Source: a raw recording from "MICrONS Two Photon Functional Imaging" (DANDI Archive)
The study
In one male mouse (P75-81), excitatory neurons in about a cubic millimetre of cortex, where primary visual cortex meets three higher visual areas, were imaged with a two-photon mesoscope over several days. The tissue was later reconstructed by electron microscopy to ask how visual responses relate to synaptic wiring.

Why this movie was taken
It is one of many fields in that survey, not chosen for any event. The mouse is awake and head-fixed on a treadmill, with stimuli in its left visual field. Single greyscale panel: GCaMP6 in excitatory neurons, brighter as calcium rises with firing. One plane 310 µm deep, 1100 x 620 µm, 2.5 µm pixels; 188 frames over 59.39 s (about 0.32 s apart), each averaging 2 raw frames. Screen: drifting oriented noise until 3.7 s and 3.8-18.8 s; 3D scene 18.9-28.8 s; sports video 28.9-38.9 and 39.0-49.0 s; 3D scenes 49.1-59.0 s and from 59.1 s. Treadmill speed is near zero throughout (3 s means at most 0.2 cm/s); pupil radius was also logged. Slight smoothing, fixed contrast, gamma 0.8; no motion or bleaching correction. Area borders are unmarked; the view may be rotated or mirrored. The clip is a short excerpt (raw frames 23201-23576 of 40000).

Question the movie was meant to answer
Which cells or regions change brightness, when, and does any change relate to the stimulus, pupil or movement?

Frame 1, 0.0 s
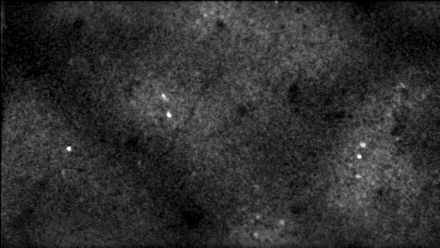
Excitatory neurons about 310 µm deep, probably near the layer 2/3 to layer 4 border, are being sampled where primary visual cortex meets higher visual areas. They receive visual input relayed through thalamus, along with local and feedback connections. When a neuron fires, calcium enters through voltage-gated channels and binds GCaMP6, which brightens quickly and fades over roughly a second, so each frame reports recent firing rather than single spikes. The clip will test which cells respond as oriented noise gives way to natural and rendered video in a mouse that stays nearly still, leaving pupil-linked arousal as the other logged influence.

At this moment, with oriented noise on screen, activity looks sparse. A handful of soma-sized spots, about 12 µm across, stand far above their surroundings: a pair in the close-up, one isolated cell, and a short row in another patch. Most other cell bodies merge with the dim neuropil, the mesh of labelled dendrites and axons. Small dark gaps are probably vessels in cross-section, and the broad dim bands probably lie under surface vessels that block light, so they need not mean silent cortex. One frame cannot separate firing cells from ones that are constantly bright through high indicator expression or poor health; fading would distinguish them.

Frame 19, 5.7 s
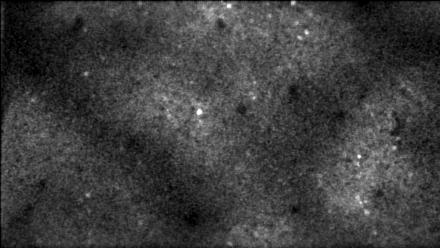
A second wave of activity has recruited a different set of neurons. Most of the cells first seen bright, including the isolated one and the pair, fade over two to three seconds. That settles the earlier doubt: they carried calcium transients rather than constant label. One cell in the row keeps a strong signal, dipping and recovering, probably through repeated firing.

Between 2.9 and 3.8 s the neuropil brightens broadly and new somata light up, notably in the upper patch, where at least four are on by 3.5 s. The noise clip changes only at 3.7–3.8 s, so the change cannot have started this. The old clip's last orientations are one possible cause. A small rise in arousal is another, since the pupil averages 41 camera pixels in radius at 3–6 s against 37 before; running is not supported by the treadmill.

Within the central patch, one cell lights first, then a neighbour about 25 µm away climbs through 5.7 s as the first dims. The tissue holds position, so these are two cells, perhaps with different orientation preferences.

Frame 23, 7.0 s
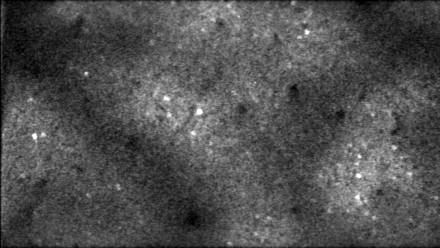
A third wave of firing builds within the same noise clip, so this one needs no clip change. The neuropil dips briefly at 6.0–6.3 s, then brightens in every patch by 6.7–7.0 s, so many axons and dendrites became active together. Individual neurons join at different times: one in the central patch at 6.4 s, a neighbour about 40 µm away at 6.7 s, and a third by 7.0 s. Far across the field, one member of a pair about 20 µm apart appears abruptly at 6.7 s and its partner by 7.0 s, as a cell in the opposite patch strengthens.

This staggered recruitment would fit cells tuned to different orientations or positions, if the noise changed direction here, on top of a shared drive. The pupil is narrowing rather than widening as the wave builds, so pupil-linked arousal is not an obvious source of that drive. The tissue stays in place to about a micrometre, so sideways movement is not creating the onsets.

The central patch's brightest neuron stays high throughout, probably through sustained firing, while a cell at the upper edge fades.

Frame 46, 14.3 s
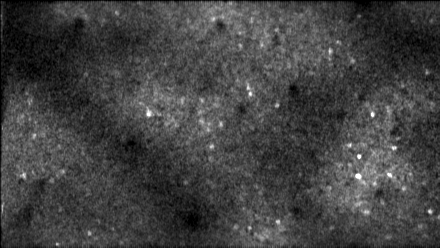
Neurons across the field keep taking turns while the same noise clip plays. The third wave crests at 7.3 s and sags by 8 s, and a fourth broad rise peaks near 11.8 s at about the same height. In the central patch, the long-bright neuron holds through 9.5 s, dims by 10.8 s and is lost in the background by 14.3 s, so its label was not constant. A cell about 135 µm away appears at 7.6 s and stays bright through 14.3 s; a neighbour roughly 15 µm from it emerges from about 11.5 s and is strong by 13.3 s. Another central cell rises from 10.2 s, peaks near 12 s and falls by 14.3 s.

The noise drifts in a series of directions, so the turnover could be differently tuned cells following them; brief responses fit that better than the longer ones, which may reflect broad tuning or recurrent drive. The neuropil swells with the somata at 11.8 s, then dims by 14.3 s with no clip change or running. The pupil narrows steadily through this stretch, so rising arousal does not explain the peak and stimulus content or intrinsic activity is likelier.

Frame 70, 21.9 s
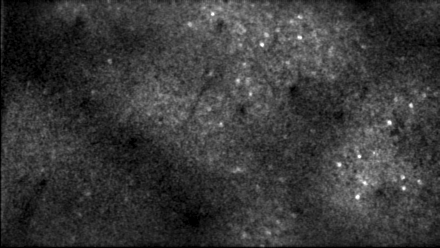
Neurons in the patch beside the irregular vessel change partners around the switch from noise to the 3D scene at 18.9 s, in two separate groups. At 18.4 s, while noise is still on screen, about six cells switch on abruptly in this patch and the upper one, including one roughly 40 µm from a neighbour active since 15.6 s. They cannot be answering the scene; the noise's last direction is likelier. A second group of about nine, spread over several patches, lights at 19.4 s with a small field-wide rise in neuropil. Half a second fits visual delay plus GCaMP rise, so these may be responses to new edges and motion, though one switch cannot prove it. The pupil also widens about now, averaging 30 camera pixels at 18–21 s against 25 before, so arousal is a rival cause.

A cell bright since before 14.3 s dims by 19.4 s, while a neighbour persists through both stimuli, perhaps because its preferred features occur in both. The upper patch was already recruiting cells at 16.8 s. In the patch at the far end of the field, an adjoining pair, or a cell with its dendrite, lights at 19.4 s and fades over about two seconds. Neuropil falls everywhere by 20.9 s, then recovers first in the upper patch by 21.9 s.

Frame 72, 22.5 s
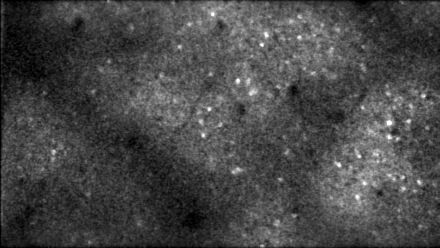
Many neurons and their neuropil brighten together within 0.6 s, midway through one 3D scene. Every patch gains, so a shared drive is probably acting on axons and dendrites across the field. The small vessels keep their places and outlines, so this is better read as calcium than as tissue moving through focus. No clip changes here and the pupil is steady, leaving scene content or intrinsic network activity as the likelier causes.

Individual neurons join on their own schedules. Beside the irregular vessel, one cell brightens at 22.2 s and stays up, while another, about 35 µm from the persistently bright neuron, appears only at 22.5 s. Several central cells strengthen over both frames, and one lights far across the field. Such staggered onsets fit GCaMP6 reporting new firing in cells with different tuning or thresholds.

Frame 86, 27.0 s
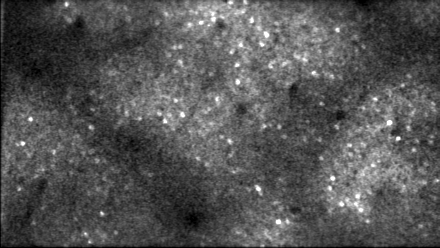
Neurons keep handing activity on within one continuous 3D scene, with vessels and tissue holding position, so these onsets securely report firing. In the central patch, the cells bright at 22.5 s mostly weaken by about 25 s. One neuron appears strongly at 23.8 s, a second about 40 µm away at 24.5–24.8 s, and a third beyond it by 26.4 s. The first two stay near their peaks for about two seconds or more instead of decaying at once, so they probably kept firing.

The patches rise in turn. The patch holding the persistently bright neuron gains most by 23.5 s, when a cluster at its margin is recruited (23.5–23.8 s), and then levels off while central neuropil slips back. From about 25 s the central, upper and opposite-end neuropil climb instead, and many upper cells light near 25.7 s, with a further burst at 27.0 s. This order weakens one uniform arousal drive, as does a steady pupil, and fits scene content reaching differently tuned or retinotopically placed neurons, though this is inference. One upper cell faint until 24.1 s is strong by 25.4 s.

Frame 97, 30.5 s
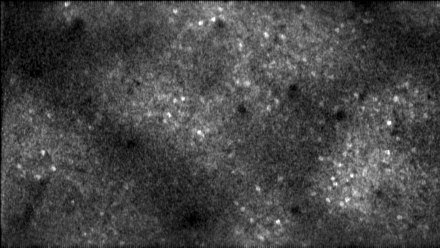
Activity reaches a broad crest at 28.9 s, exactly as the 3D scene gives way to sports video, then falls together across the field by 30.5 s. The crest was building before the switch, so the new video did not cause it. The upper patch's wave had already eased from 27.3 to 27.9 s before joining the final rise. One cell there peaks at 27.3–27.9 s. At 28.3 s another lights about 25 µm from an already active neuron; both are visible at 28.6 s and weaker by 29.2 s, as expected when firing slows and GCaMP6 releases calcium.

Some onsets straddle the switch. A central neuron and one beside the vessel light at 28.6 s, too early to be responses; two more vessel-side cells jump at 28.9 s and another central one at 29.2 s, which fits a visual response only loosely. New onsets are no commoner here than at many other moments. After 28.9 s the vessel-side, upper and central neuropil dim by similar fractions, which does suggest a shared loss of drive. Against this trend, a pair in the patch at the opposite end switches on at 30.2–30.5 s.

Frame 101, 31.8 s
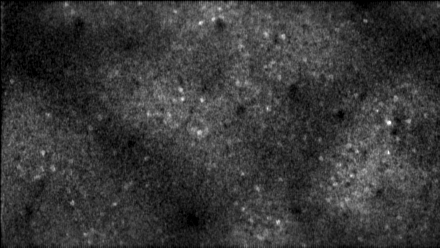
Activity keeps falling across the whole field within one sports video. In the patch holding the persistently bright neuron, the marginal cluster and surrounding neuropil dim stepwise from 30.5 to 31.8 s, at about the pace expected when firing slows and GCaMP6 releases calcium. The upper, central and opposite-end neuropil dim by nearly the same fraction, so this decline is more shared than the earlier patch-by-patch rises. A quieter stretch of video could explain it, as could falling arousal: the pupil averages 22 camera pixels in radius at 30–33 s against 26 in the previous three seconds.

Some neurons run against the trend. One about 50 µm from the persistent cell, already seen at 22.5 s, reappears at 30.8 s and remains. Two central cells emerge by 31.1 s and stay visible. In the upper patch, one cell peaks at 31.1 s as a neighbour about 40 µm away weakens. The vessels do not move, so cell-specific firing continues beneath the shared decline.

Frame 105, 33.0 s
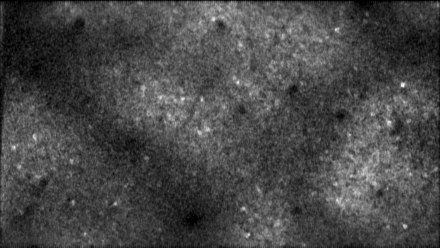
The shared decline reverses within the same sports video: neuropil brightens in all patches by 33.0 s, by similar fractions and with the same timing. With no clip change or running, and with the pupil still small, a busier stretch of video or intrinsic network activity is a likelier cause than rising arousal.

Individual neurons still follow their own schedules. One at the upper patch's edge appears at 32.4 s and stays visible. Another, about 100 µm from the persistent neuron, emerges at 32.7 s and is strong at 33.0 s, a stepwise rise that fits GCaMP6 following a burst. Two opposite-end cells stand out only at 33.0 s, while the earlier upper pair fades.

The marginal cluster continues its decay and loses its distinct somata by 32.4 s, just before its neuropil recovers. The persistent neuron also begins to dim from 32.7 s while its neighbours and their neuropil brighten. Focus has not visibly changed, so its own firing is probably easing.

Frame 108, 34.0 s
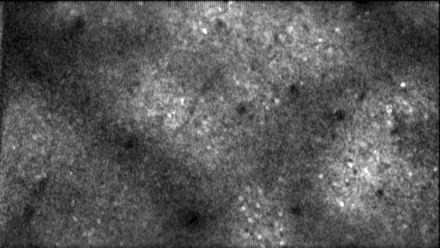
The rise in activity continues in every patch and reaches a field-wide crest at 34.0 s. The upper, central and vessel-side neuropil climb by similar fractions and the opposite-end patch by less, so the drive is largely shared, with some local weighting. The unchanged sports clip may have become richer in motion or edges, though this is a guess; the pupil stays small, which argues against a surge of arousal.

Cells still differ. In the upper patch, one neuron goes from faint at 33.0 s to clear at 33.3 s and among the brightest at 33.7 s, then holds, while a second, roughly 290 µm away, emerges at 33.3 s and stays visible; both fit bursts followed by GCaMP6's slower decay. Several somata near the lower edge of the field also become distinct. Meanwhile some central cells and the newly seen opposite-end pair fade even as their neuropil rises.

Small dark rounds inside the brightest neuropil by 34.0 s are probably quiet cell bodies, nuclei excluding GCaMP6 or capillaries. The persistent neuron does not recover: against its brightening surroundings it remains dimmer than before 32.7 s.

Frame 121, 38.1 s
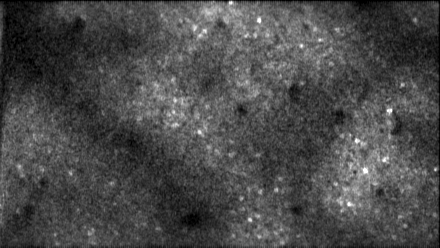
Shared activity dips at 35.2–35.6 s, crests again at 37.4 s as high as at 34.0 s, and then drops quickly by 38.1 s, all within one sports clip. The pupil is near its smallest, so this second crest occurs at low arousal.

Neurons in the patch beside the irregular vessel keep passing activity among neighbours through both swings. One cell peaks at about 35 s and is lost by 38.1 s. Another, about 40 µm from the patch's central neuron, stands out at 35.6 s and fades over roughly two seconds. The central neuron is a compact soma by 36.2 s and grows brighter through 38.1 s, probably through sustained firing. A vessel-edge cell peaks at 37.5 s, as two new cells light at 37.2–37.5 s, and a further one switches on abruptly at 38.1 s against the falling background.

In the upper patch, a neuron emerges at 36.2 s and remains bright for about two seconds. These separate schedules fit differently tuned cells following changing video content, on top of a fluctuating shared drive. Vessels and tissue hold position at 38.1 s, so the final dimming is probably a real fall in activity.

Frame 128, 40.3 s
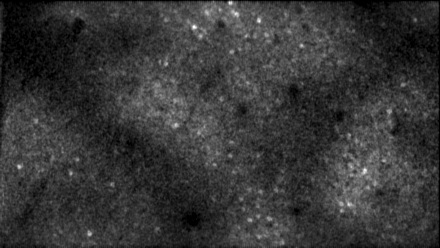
The cortex continues its shared decline across the switch between two sports videos (38.9–39.0 s). Neuropil pauses with a slight rise at 39.0–39.3 s, then falls by a similar fraction in every patch through 40.3 s. The pause begins in the first frame after the switch, too soon for a visual response, and no surge marks the new clip. Less effective stimulus content or a lower intrinsic drive could reduce firing together; the pupil is small but not shrinking further.

Cell schedules straddle the switch. In the vessel-side patch, the neuron that flared at 38.1 s fades from then on, too early to blame on the new clip. A neuron near the lower edge brightens at 38.4 s and holds through both videos. An upper-patch cell climbs from 39.0 s to a peak near 40.0 s, and another between the upper and central patches brightens at 39.1 s and eases after 39.7 s. Their timing is near the switch, but few cells start here and chance turnover remains possible. Two opposite-end cells remain visible.

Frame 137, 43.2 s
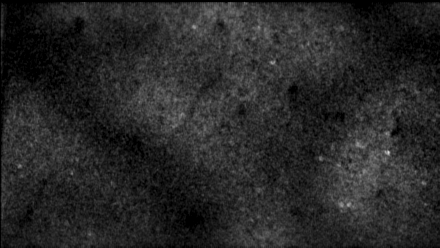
Firing narrows to a few cells, mostly in the patch beside the irregular vessel, as the field goes quiet within the same sports video. From 40.7 s the neuropil and the lower-edge and opposite-end cells fade. The vessel-side neuropil does not brighten; it and the upper neuropil merely hold level from about 41.0 to 41.6 s while the central and opposite-end neuropil dim, and then they fall too.

Against that quiet background, the vessel-side neuron bright at 40.3 s fades as another lights at 41.0 s, a second about 75 µm away at 41.3 s, and a weaker third at the margin. They come about two seconds after the clip change, so motion or edges within the video are a likelier trigger than its onset. They stay visible through 42.6 s, as expected of calcium transients. One upper-patch cell peaks near 41.9 s and then fades.

By 43.2 s all of these cells and the neuropil are dimmer. The vessels are unchanged, so firing is probably waning rather than leaving focus. The pupil remains small, which fits low arousal without proving it is the cause.

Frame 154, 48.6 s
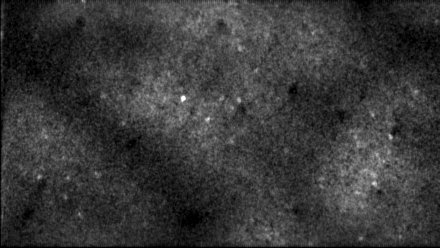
The cortex leaves its quietest state in two steps. Neuropil is lowest at 46.3 s, rises together in all patches at 46.6–47.3 s, sinks back by 47.9 s, then climbs again through 48.6 s. The sports video does not end until 49.0 s, so its replacement cannot be the trigger. Video content could be, and so could arousal: the pupil averages 27 camera pixels in radius at 45–48 s against 21 in the previous three seconds, the first such widening to accompany a broad rise since the field went quiet.

Firing first rests with few cells. In the vessel-side patch the lower pair is lost by about 45 s. One neuron lights abruptly at 44.8 s, roughly 25 µm from a fading neighbour, stays up to 45.7 s and dims over the next second or two. Across the field, another patch recruits cells from 46.7 s, with the first small rise, and at least three are visible by 47.6 s.

The central patch joins last. One neuron is faint at 47.6 s and stronger at 48.6 s. Another, about 80 µm away, goes from undetectable at 47.9 s to the field's brightest at 48.6 s, suggesting an intense burst.

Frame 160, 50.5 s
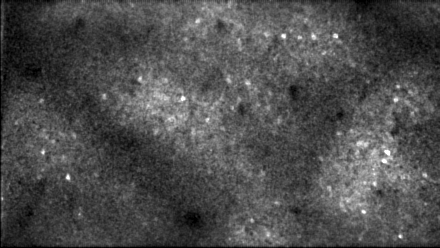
Neurons in every patch fire together in a strong shared surge by 50.5 s, after the 3D scene replaces the sports video at 49.1 s. It is the most synchronous recruitment so far, with about fifteen cells starting at once. Neuropil first dims through 49.9 s and rises only about a second after the switch, longer than visual delay plus GCaMP6 rise should need. Scene content after the onset is therefore a likelier trigger than the switch itself. The pupil has stayed wider since about 45 s, so raised arousal may contribute.

In the vessel-side patch, one neuron brightens at 48.9 s, before the switch, and fades slowly. A second cell leads at 50.2 s, then flares with a neighbour about 25 µm away. In the upper patch, one cell lights at 50.2 s and by 50.5 s stands in a row of four spanning 130 µm, while an opposite-end cell jumps at 50.2 s. Single-cell leads before broad recruitment suggest differing tuning or thresholds under a common drive; the patches' neuropil rises within about 0.1 s of one another.

The central cell's intense signal lasts to 49.9 s before weakening, which supports a genuine burst.

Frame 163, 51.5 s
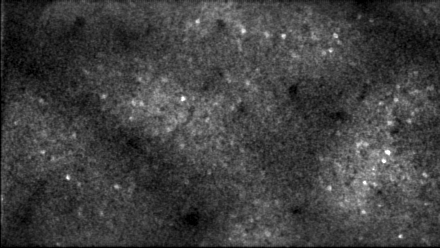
The shared surge breaks up within the same 3D scene: after a crest at 50.8 s, neuropil dims by a fifth to a quarter in every patch, while selected neurons keep firing. A drop in common drive, from scene content or intrinsic network activity, could do this. The vessels keep their outlines through the dimming, so it is unlikely to be a change of focus, and the pupil shows no narrowing to match a fall this quick, though it was averaged over three seconds.

In the upper patch, the row of four loses its inner members by 51.1 s while the outer two weaken but remain. A pair about 18 µm apart brightens just below the row at 50.8 s, and another neuron appears at 51.1 s and holds, about 100 µm beyond the row. The vessel-side pair stays bright as a neighbour roughly 75 µm away joins at 51.1 s, in the place of the cell that was persistently bright under the earlier clips. These later onsets fit differently tuned cells following the scene.

The bright central neuron persists while its surroundings dim, favouring sustained firing.

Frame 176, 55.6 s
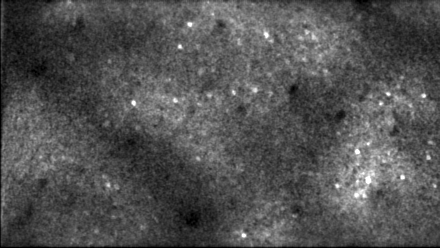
The cortex passes through another trough and into a new shared rise within the same 3D scene, so neither depends on a clip switch. Neuropil sinks by 52.7 s and stays low to about 54.3 s as the upper row, the bright central neuron and the vessel-side pair fade over one to two seconds or more, as expected when firing slows and GCaMP6 releases calcium. The pupil is slightly wider than before, so the trough does not follow falling arousal.

Recruitment restarts before the neuropil recovers. In the vessel-side patch, one neuron strengthens from about 52.4 s and stays bright to 55.6 s; a second, roughly 130 µm away, is strong by 54.0–54.3 s, a third lights at 54.9 s, and two neighbours within about 40 µm of the third join by 55.6 s. Neuropil starts up in every patch at 54.9 s, but more steeply by the vessel, which reaches any given fraction of its rise about a third of a second ahead. So small a lead could reflect scene content reaching part of the visual map first, but needs repeats.

One inner member of the upper row reappears, suggesting renewed firing, while a central neuron about 25 µm from the earlier bright one lights at 54.6–54.9 s and remains.

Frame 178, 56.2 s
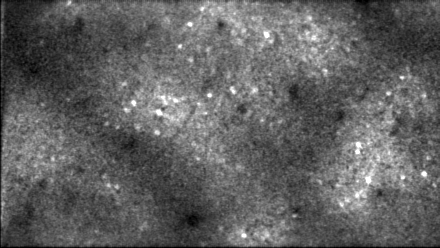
The shared rise continues in every patch within one 3D scene, with the central and upper patches now gaining most. The vessel-side patch, which rose first, still brightens but more slowly, so the wave is evening out across the field rather than leaving it. Central neuropil is brighter by 55.9 s. One neuron there climbs steadily through 56.2 s, as GCaMP6 would during continued firing. Another is absent at 55.9 s and strong at 56.2 s, when a third, roughly 50 µm beyond it, first stands out.

In the vessel-side patch some recently lit lower cells dim while their neighbours take over: one bright cell gains a neighbour about 17 µm away, a lower cell jumps between 55.6 and 55.9 s, and another flares near the field's edge at 56.2 s. Such opposite trends within one patch fit differently tuned cells following the scene, on top of a drive the whole field shares. The pupil has been relatively wide for several seconds, so arousal may contribute to that shared part.

No vessel changes and no cell vanishes between frames, so focus is an unlikely source of the turnover.

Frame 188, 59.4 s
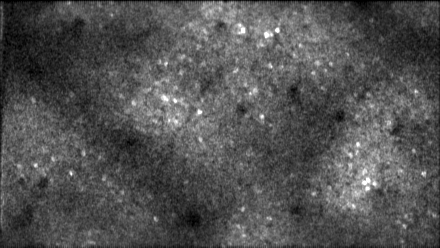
Shared activity crests at 57.8 s, the highest of the clip, and then falls in every patch by about a fifth to a quarter before the recording ends. Central neurons complete a handover on the way. The isolated central cell fades by 57.8 s. A pair about 15 µm apart flares at 56.8 s and weakens over the next two to three seconds, while a cell about 65 µm away stays visible longer. Another appears at 57.8 s, about 50 µm from the faded cell, and persists. Vessel-side neuropil stays strong through about 58.4 s. Several opposite-end cells appear by 56.8 s and remain.

By 59.4 s neuropil dims broadly, yet one upper cell beside the persistent neuron flares at 59.1 s, and a tight vessel-side cluster has gained a member since 58.8 s. Both began before or at the moment the scene switched at 59.1 s, so neither can be a visual response to the new scene; the decline also started earlier. Cell-specific turnover beneath a shared swing fits changing visual content or intrinsic network activity. Running is unlikely, and the pupil narrows slightly in these last seconds, so arousal remains a possible contributor to the decline.

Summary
Excitatory neurons where V1 meets higher visual areas combine visual input with local, feedback and arousal-related drive. When they fire, calcium enters and GCaMP6 brightens; neuropil reports pooled axons and dendrites. Firing was sparse at 0 s, then different cells took turns through the noise, with broad rises from about 3 s and crests at 7.3 and 11.8 s. A small rise followed the 3D scene's start at 18.9 s, a dip came at 21 s, and patches rose in turn to a crest at 28.9 s. Under sports video, activity fell by 32 s, crested at 34.0 and 37.4 s and was lowest near 46 s. It recovered in two steps by 48.6 s, before the clip ended. A synchronous surge came at 50.5 s, a trough near 53–54 s, and the highest crest at 57.8 s. Strong single-cell signals typically lasted several seconds, suggesting sustained or repeated firing. The tissue moved only a micrometre or so sideways and no vessel came or went, so the swings are mainly calcium, though one plane cannot exclude small depth changes.

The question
The movie answers this partly. Which cells change, and when, is fairly clear: sparse cells at 0 s give way to others, a central neuron flares at 48.6 s, and about fifteen cells start together at 50.5 s. Most neuropil change is common to the whole field, with about 96% of its variance shared by four patches. The link to stimulus is weak: only the 18.9 s switch was followed promptly by a rise, and about six cells had already lit at 18.4 s. Counting new onsets after each switch gave nothing unusual, and major rises began mid-clip. The pupil does not explain the whole record. It narrowed from 41 to 24 camera pixels while activity climbed and peaked in the first 15 s, was smallest during the 34–37 s crests, yet widened from 21 to 32 as activity recovered after 45 s. Over all 3 s averages the correlation was about −0.2. Running is unlikely to explain the changes.

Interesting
The field swings together, sometimes without a clip change or a wider pupil. In V1, neuropil fluctuations unrelated to the stimulus are coherent over at least 200 µm (PMC5519560), and arousal can depolarise or hyperpolarise visual areas (PMC5883328), so intrinsic activity or content-driven input could dominate. Confidence is moderate; test with repeated clips and frame-by-frame pupil and face video.

Patches occasionally part company. The vessel-side patch leads near 23.5 s and by about 0.3 s near 55 s. Local scene content might reach different retinotopic zones. Confidence is low to moderate; test with receptive-field maps and repeated clips.

Close neighbours sometimes fire together, as in the pair at 56.8 s and the tight vessel-side cluster at 59.4 s. They may share inputs or connect to each other, but chance and neuropil contamination could mimic this. Confidence is low; compare correlation with distance across the full recording, then check matched cells for shared synaptic partners.

